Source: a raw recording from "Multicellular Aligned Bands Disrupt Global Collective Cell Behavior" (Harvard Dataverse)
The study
The authors confine primary pig aortic valve interstitial cells to microcontact-printed circular collagen islands (nominally 400 µm across) on polyacrylamide gels of about 20 kPa, and study how the cells behave collectively. Cell type is inferred from the paper; the files are unlabelled.

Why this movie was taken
It is one of a series of untreated islands in standard medium (DMEM, 10% FBS), imaged about daily on culture days 1-4. Separate experiments used time-lapse or calcium depletion. Single panel, grey, 10x phase contrast, no fluorescence shown; about 1 µm per pixel (inferred). Four frames at 0, 27.5, 50.8 and 80.1 h; 0 h is culture day 1, about 24 h after seeding. Per the paper, medium was changed every 48 h and a caspase dye (not shown) was added before imaging. The island was relocated and cropped each day, so position, focus and optical contrast vary; single cells cannot be followed between frames. Each frame was divided by its smoothed background and given one fixed contrast.

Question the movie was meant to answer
How, if at all, do the number, shape and arrangement of cells on a confined circular island change over several days?

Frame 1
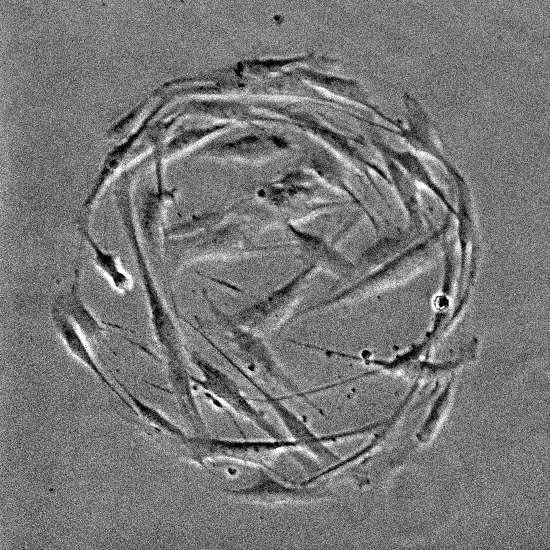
Valve interstitial cells are the fibroblast-like cells that maintain the aortic valve's matrix. In culture they attach to collagen through integrins, pull on it with actomyosin stress fibres, and can activate into myofibroblasts. Here collagen is printed only as a disc on a gel of about 20 kPa, which gives the cells adhesion inside the circle and almost none outside. Cells meeting that boundary can turn along it, pile up or round up, and neighbours align by contact. The series asks whether division, loss and shared contractility change this community over days.

About a day after seeding, the cells have attached, spread and already read the boundary: long spindle cells bend along the rim, bundled most thickly on its upper arc, while the gel outside stays essentially empty. Order has not reached the interior, where straight, thin cells cross at steep angles and leave open, apparently cell-free collagen between them. So the island is sub-confluent, with room to fill. At the left edge one cell has a thick, bright-haloed body on a thin tail, so it is poorly spread, perhaps retracting or still spreading. A small round body near the right rim could be a dying, loosely attached or dividing cell; phase contrast alone cannot say.

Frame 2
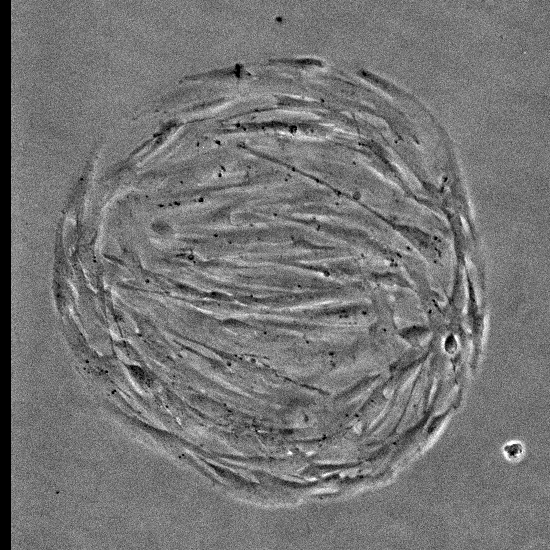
Over this first day the community has closed its gaps and turned from crossing individuals into a nearly continuous sheet. Many more narrow, closely packed cell bodies now cover the collagen, including the left flank that was bare beside the poorly spread cell. Division is the likely main source, helped by spreading, though no mitosis was caught. The printed edge still holds, with the gel outside nearly empty.

Crowding has brought order inward: central cells now lie roughly parallel across the island, while those at the rim still follow its curve. Elongated cells that bump into neighbours tend to turn alongside them, so this probably reflects contact alignment. The two orientations conflict at the left and right flanks, where central cells meet the rim steeply; on the right they fan toward it near a rounded, haloed cell. In other confined spindle-cell layers, such mismatches form paired orientation defects. Whether that cell is dividing, dying or loosening is unclear.

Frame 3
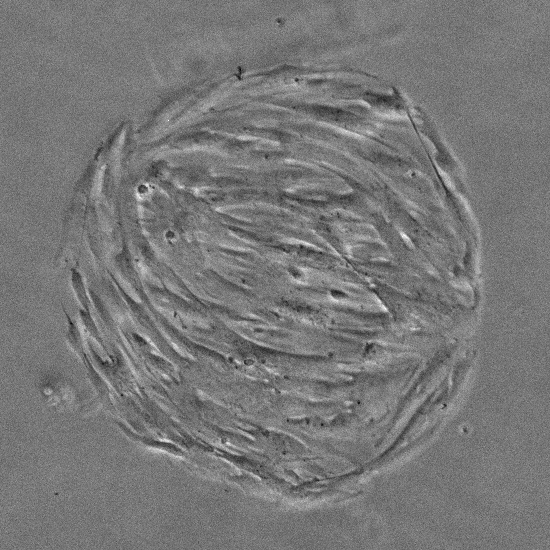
The island is now an almost gap-free community, so change has shifted from filling space to rearranging the sheet. Packing across the central band has not measurably tightened: neighbouring cell edges lie about 19 µm apart, as they did at the last visit. Further narrowing or net growth is therefore not shown, although softer contrast could hide a modest change. The outline has barely changed, so adhesion still confines the cells and any shared pulling has not visibly shrunk or detached the sheet.

The aligned domain has turned and gained ground. Relative to fixed marks on the gel, the central band has tilted by about 13°, and cells on the lower left flank that met the rim steeply now sweep in parallel from the edge, as contact alignment would predict. Both mismatch sites have shifted toward the rim: the left one by about 50 µm, up to where rim and interior cells diverge beside a small haloed body, and the right one by about 40 µm, to where bundles converge at the edge. Each site has the form of a +1/2 orientation defect, the pair that spindle cells form on small discs (PMC8767198). The rounded cell on the right is no longer evident; it may have detached, died or respread. Static daily views cannot show whether cells turned, moved or were replaced, or whether stress concentrates at the defects.

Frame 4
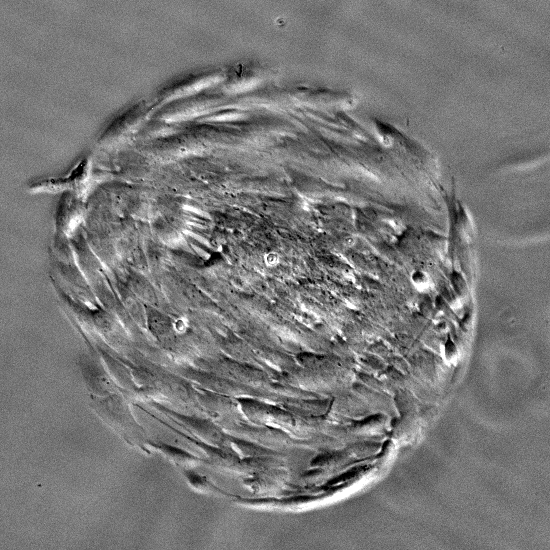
The community has become a less even tissue and may be thickening, possibly because confined cells keep dividing and start to overlap; in dense myoblast sheets, cells that divide without room to intercalate end up stacked (PMC10019763). Rim bundles now stand in strong relief, especially along the upper and lower arcs, and single spindles are harder to separate in the granular centre. Phase contrast rises in sister islands on the same day too, so relief alone does not measure thickness. A tilted aligned band still crosses the island, and the overall outline is nearly unchanged.

Strain or weakened adhesion may be showing at the two flanks where orientations conflicted. On the right, two clearly rounded, haloed cells and several smaller bodies cluster near the earlier mismatch; they could be dying, dividing or loosening. At the upper left, a thick process juts past the printed boundary. The edge also yields elsewhere: well over 100 µm from the right-hand mismatch, the lower rim bundle ends in a dark knot, leaving a flatter stretch set slightly inward, so cells there have rearranged or partly retracted. Two sister islands have notched edges on this day, so local retraction is not peculiar to this one. Inside, short parallel ridges and a sharp-edged patch may be folds or partial detachment under contractile tension, which these images cannot measure.

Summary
Valve interstitial cells grip printed collagen, pull on it and align with their neighbours, while the bare gel around the disc holds them in. At 0 h, about a day after seeding, spindle cells already curved along the rim, while crossing cells left open collagen in the interior. By 27 h the community had nearly closed its gaps, probably mainly by division helped by spreading. A parallel band crossed the centre and met rim-following cells steeply at the left and right flanks, forming the two +1/2 orientation defects known from spindle cells on discs (PMC8767198). By about 51 h (labelled 53 h) packing in the band had not measurably tightened, but the band had tilted by about 13° and both defects had shifted toward the rim, leaving smoother alignment at the lower left. At 80 h the sheet looked less even and possibly thicker, with rounded cells clustered at the right, a process jutting out at the upper left and a flattened lower-right edge. Overlap, contraction and local loss of adhesion could explain this, but phase contrast shows neither force nor cell fate.

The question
The movie answers partly. Coverage clearly rises from 0 to 27 h, when open collagen fills, and cell number almost certainly rises with it: the spacing of cell edges across the centre falls from about 32 to 19 µm. From 27 to 51 h that spacing stays near 19 µm, so a further increase is not shown; at 80 h overlap and changed contrast prevent counting. Cell shape shifts from well-separated spindles and flat cells to narrow, packed ones by 27 h; individual outlines are partly lost by 80 h. Arrangement is answered best: crossing interior cells at 0 h become a parallel band by 27 h, which tilts by 51 h and persists to 80 h while rim cells keep following the edge. The overall outline changes little until local irregularities appear at 80 h. Three sister islands also fill in and keep an aligned band, but daily frames cannot separate division, death and movement.

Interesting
1. Rounded cells recur near the right flank at 0, 27 and 80 h, though not clearly at 51 h. At 27 h one sat about 40 µm from the right-hand defect, and defects can induce apoptosis in some cell populations (PMC8767198), so orientation mismatch may promote rounding or loss. Recurrence is fairly certain, cause is not: rounding at 0 h precedes the ordered band, and sister islands show rounded cells in varied places. Map caspase and mitotic markers against orientation across many islands.

2. The central band tilts by about 13° between 27 and 51 h, while marks on the gel rotate by less than 1°, so crop rotation is not the cause. The left defect moves about 50 µm and the right about 40 µm toward the rim. Bands in three sister islands turned by only a few degrees or less, so the tilt is not a general rule. The aligned cells may reorient collectively, or turnover may replace them. Hourly imaging with sparsely labelled nuclei would distinguish these.

3. At 80 h, short ridges lie inside the upper-left flank, near the process crossing the boundary. Tension may be folding the sheet or gel while cells bridge outward; low confidence, since overlapping cells could look similar. Edge notches in two sister islands on the same day suggest that local retraction is common. Confocal imaging and traction microscopy, with and without a myosin inhibitor, would test this.

